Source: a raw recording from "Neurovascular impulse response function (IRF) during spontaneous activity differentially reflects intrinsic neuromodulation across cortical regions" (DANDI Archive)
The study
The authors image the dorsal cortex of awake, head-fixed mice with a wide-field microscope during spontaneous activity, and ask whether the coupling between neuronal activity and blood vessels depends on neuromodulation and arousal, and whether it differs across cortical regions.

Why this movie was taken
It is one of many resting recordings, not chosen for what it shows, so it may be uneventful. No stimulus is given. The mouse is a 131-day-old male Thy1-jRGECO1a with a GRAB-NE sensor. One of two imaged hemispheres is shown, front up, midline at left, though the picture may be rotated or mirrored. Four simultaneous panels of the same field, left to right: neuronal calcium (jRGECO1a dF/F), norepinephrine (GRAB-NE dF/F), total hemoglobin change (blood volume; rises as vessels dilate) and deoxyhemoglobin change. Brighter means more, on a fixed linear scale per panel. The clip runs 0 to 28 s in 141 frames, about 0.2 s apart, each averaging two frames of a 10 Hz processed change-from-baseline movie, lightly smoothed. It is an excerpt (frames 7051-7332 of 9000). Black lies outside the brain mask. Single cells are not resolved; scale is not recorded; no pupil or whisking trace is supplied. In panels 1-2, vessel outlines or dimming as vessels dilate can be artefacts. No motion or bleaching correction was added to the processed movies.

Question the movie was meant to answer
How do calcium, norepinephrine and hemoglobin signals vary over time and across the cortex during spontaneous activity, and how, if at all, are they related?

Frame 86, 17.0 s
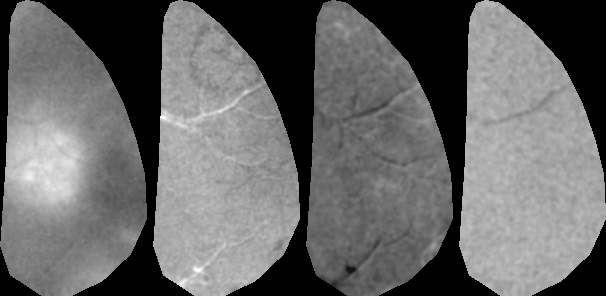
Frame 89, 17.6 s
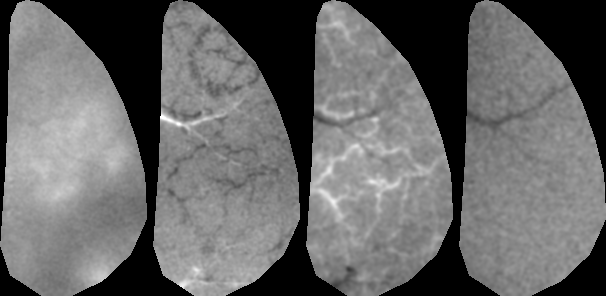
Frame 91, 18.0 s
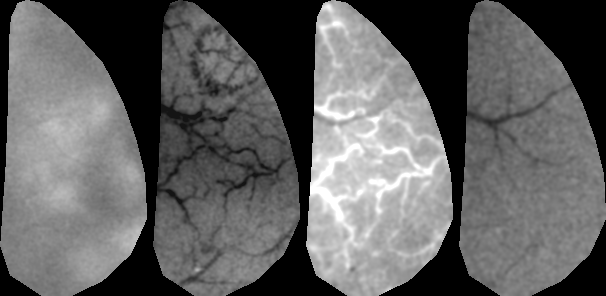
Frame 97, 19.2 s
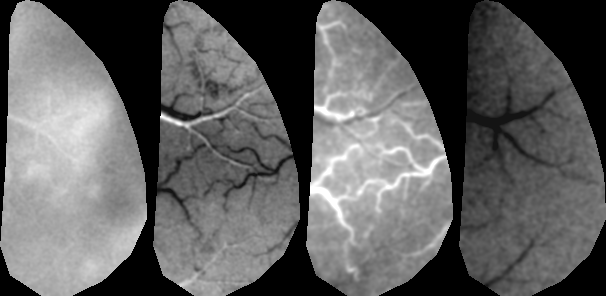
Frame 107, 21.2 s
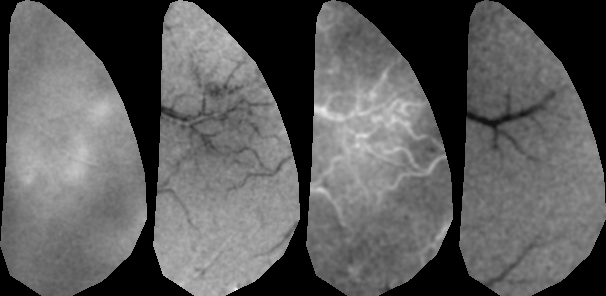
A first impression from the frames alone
The second, stronger calcium event yields a smaller and more local blood response than the first. Seen: the firing that starts at 16.6 s and turns broad at 17.4 s is followed by hemisphere-wide arterial filling that peaks at 18.2-18.4 s. The strongest calcium event, 20.2-20.4 s, adds only a local gain in fine central and anterolateral branches by 20.8 s. Meanwhile the large arteries subside, and frontal and posterior tissue empties by 21.2 s. Known: dilated arteries have less reserve, and responses to closely spaced events need not add linearly. Inference: neurovascular gain fell within about 3 s, or the first response contained a global component (arousal, blood pressure, conducted dilation) that the second lacked. Later norepinephrine constriction could also trim the surround, isolating the locally driven part. Calcium amplitude alone does not predict volume here.

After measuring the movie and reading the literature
Stronger burst, less blood: mostly a shared loss
In one resting mouse, a second and stronger burst of cortical activity was followed by less blood filling than the first, mostly because a blood-volume rise shared by the whole imaged hemisphere faded between them, while the extra blood going to the most active tissue changed little or fell modestly.

What could not be tested comes first: there is no pupil, whisking or pressure trace, the norepinephrine panel is strongly shaped by hemoglobin absorption, and only 28 of about 900 seconds were available. The cause is therefore inferred. The claim concerns one event pair in one movie.

Seen. Two bursts come about 3 s apart. The first begins in medial-central cortex near 16.6 s; the second, 19.2-21 s, covers central and anterolateral cortex. Calcium is stronger in the second, 5.07% against 3.64%, and clipped only there. Blood volume is 3.11 uM above baseline after the first and 2.20 after the second. Fine anterolateral and central branches gain while large posterior arteries fall. The first reader saw this correctly, except that anterolateral volume equals its first peak and frontal tissue merely returns to baseline by 21.2 s.

Across 198 blocks, blood volume rises by 0.51 uM per percent calcium in the first event and 0.49 in the second, while the part not tied to local calcium drops from +1.27 to -0.30 uM. Each blood map follows its own calcium map. An offset change explains 81% of the variance, a gain change with common offset 74%. The offset fell in all 24 lag and window combinations tried, and all 198 blocks drop, though not uniformly.

Against a fixed local gain: with windows on the late peak, the slope falls from 0.56 to 0.44 at 1.0 s lag and from 0.59 to 0.36 at 1.6 s, and at the shortest lag the two models tie in two of three windows. Slope also peaks between events. So the shared loss is the larger part; some loss of local gain may add to it.

Same-mouse linear calcium kernels predict a larger second response, even with a free 8 s global kernel; kernels from several other movies predict a smaller one but miss its size. Steps of this offset size never occur in this movie before 13 s (0 of 49) but make up 2-13% elsewhere, so slow vasomotion is a live alternative to arousal or norepinephrine.

Other movies are mixed: a stronger second burst gave less volume in 3 of 7 hand-set pairs; the offset fell in 8 of 10, but in 0 of 2 automatic pairs outside this movie.

Averaging and smoothing are too fine to make this, clipping works against it, and excerpting may have caught a rare pair. Local plus global blood signals are known (PMC4922613), as is summation with ongoing fluctuations (PMC3488699); the source abstract already ties failed prediction to arousal and norepinephrine. What is new is one cleanly separable example.

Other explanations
1) Local gain fell / dilated arteries lack reserve as the main cause: about 12%; as a partial contributor, about 35%. For: slope falls by up to about 40% in late-peak windows at long lag, large arteries subside. Against: offset-only fits better than gain-only in most windows.
2) One linear calcium-to-HbT kernel with overlap: about 15%. Same-mouse kernels give later/earlier 1.32-1.38 in-sample and 1.52-1.55 from 16124003, observed 0.66; a free 8 s global kernel still gives 2.25 then 2.93 uM against 3.35 then 2.20 observed. In its favour: kernels from other movies with an undershoot give a smaller second response (16123983, 16124021, 16124028; also 16124037 in some regions), but miss the size (at most 1.13 uM in a check for those three).
3) Norepinephrine constriction: about 35% as contributor. For: GRAB-NE residual after hemoglobin regression rises from about -0.1% to +0.6-0.8% after 18.8 s, or only to +0.1-0.4% with other regressions; offset against GRAB-NE at high calcium r -0.76 to -0.97 in the four other NE movies. Against: +0.13 in the acetylcholine-sensor movie 16123983, and HbT explains 66% of the main NE trace, so these correlations are partly circular.
4) Ordinary vasomotion phase: about 30%; see rarity figures.
5) Processing or display artefact: about 3%. Two-frame averaging (0.2 s) and 1-1.5 px smoothing are far finer than a 3 s, field-wide change; clipping works against the effect. Excerpting to 28 s could make a rare pair look typical and limits kernel tests. Imperfect hemoglobin correction of calcium cannot be excluded but is small next to the focal peaks.

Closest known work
Nearest: PMC4922613 (opened, passages), awake mouse visual cortex: hemodynamics as a sum of a local and a global component, the global one correlated with pupil. Same additive split; differs in visual stimulation, no simultaneous calcium, no successive bursts.
PMC3488699 (opened, passages), anesthetized rodents: evoked and ongoing HbT sum linearly, so phase alters response size. Same principle; differs in whisker stimuli and anesthesia.
PMC10592480 (opened, passages), awake Thy1-jRGECO1a wide-field: HbT follows lagged calcium, consistent with a linear HRF; names global and systemic modulations. Same preparation; no paired-burst test in the passages read.
PMC7758068 (abstract only): sleep-related HbT changes exceed sensory-evoked ones two- to fivefold.
Left as new: only a single spontaneous pair in which the two parts can be separated block by block.

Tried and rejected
General first-of-bout bonus: automatic pairs 1 of 3, stronger-second-gives-less 3 of 7 hand-set pairs. A strictly fixed local gain: dropped, since slope depends on lag and window. Gain-only models: worse in most windows. Linear kernels, local, local+global and free 8 s global: same-mouse ones get the order of the peaks wrong. Raw GRAB-NE as regressor: R2 0.65 to 0.71 and nearly equal predicted peaks, but contaminated by hemoglobin. Block onset order: no relation (r 0.00), too coarse at 0.2 s.

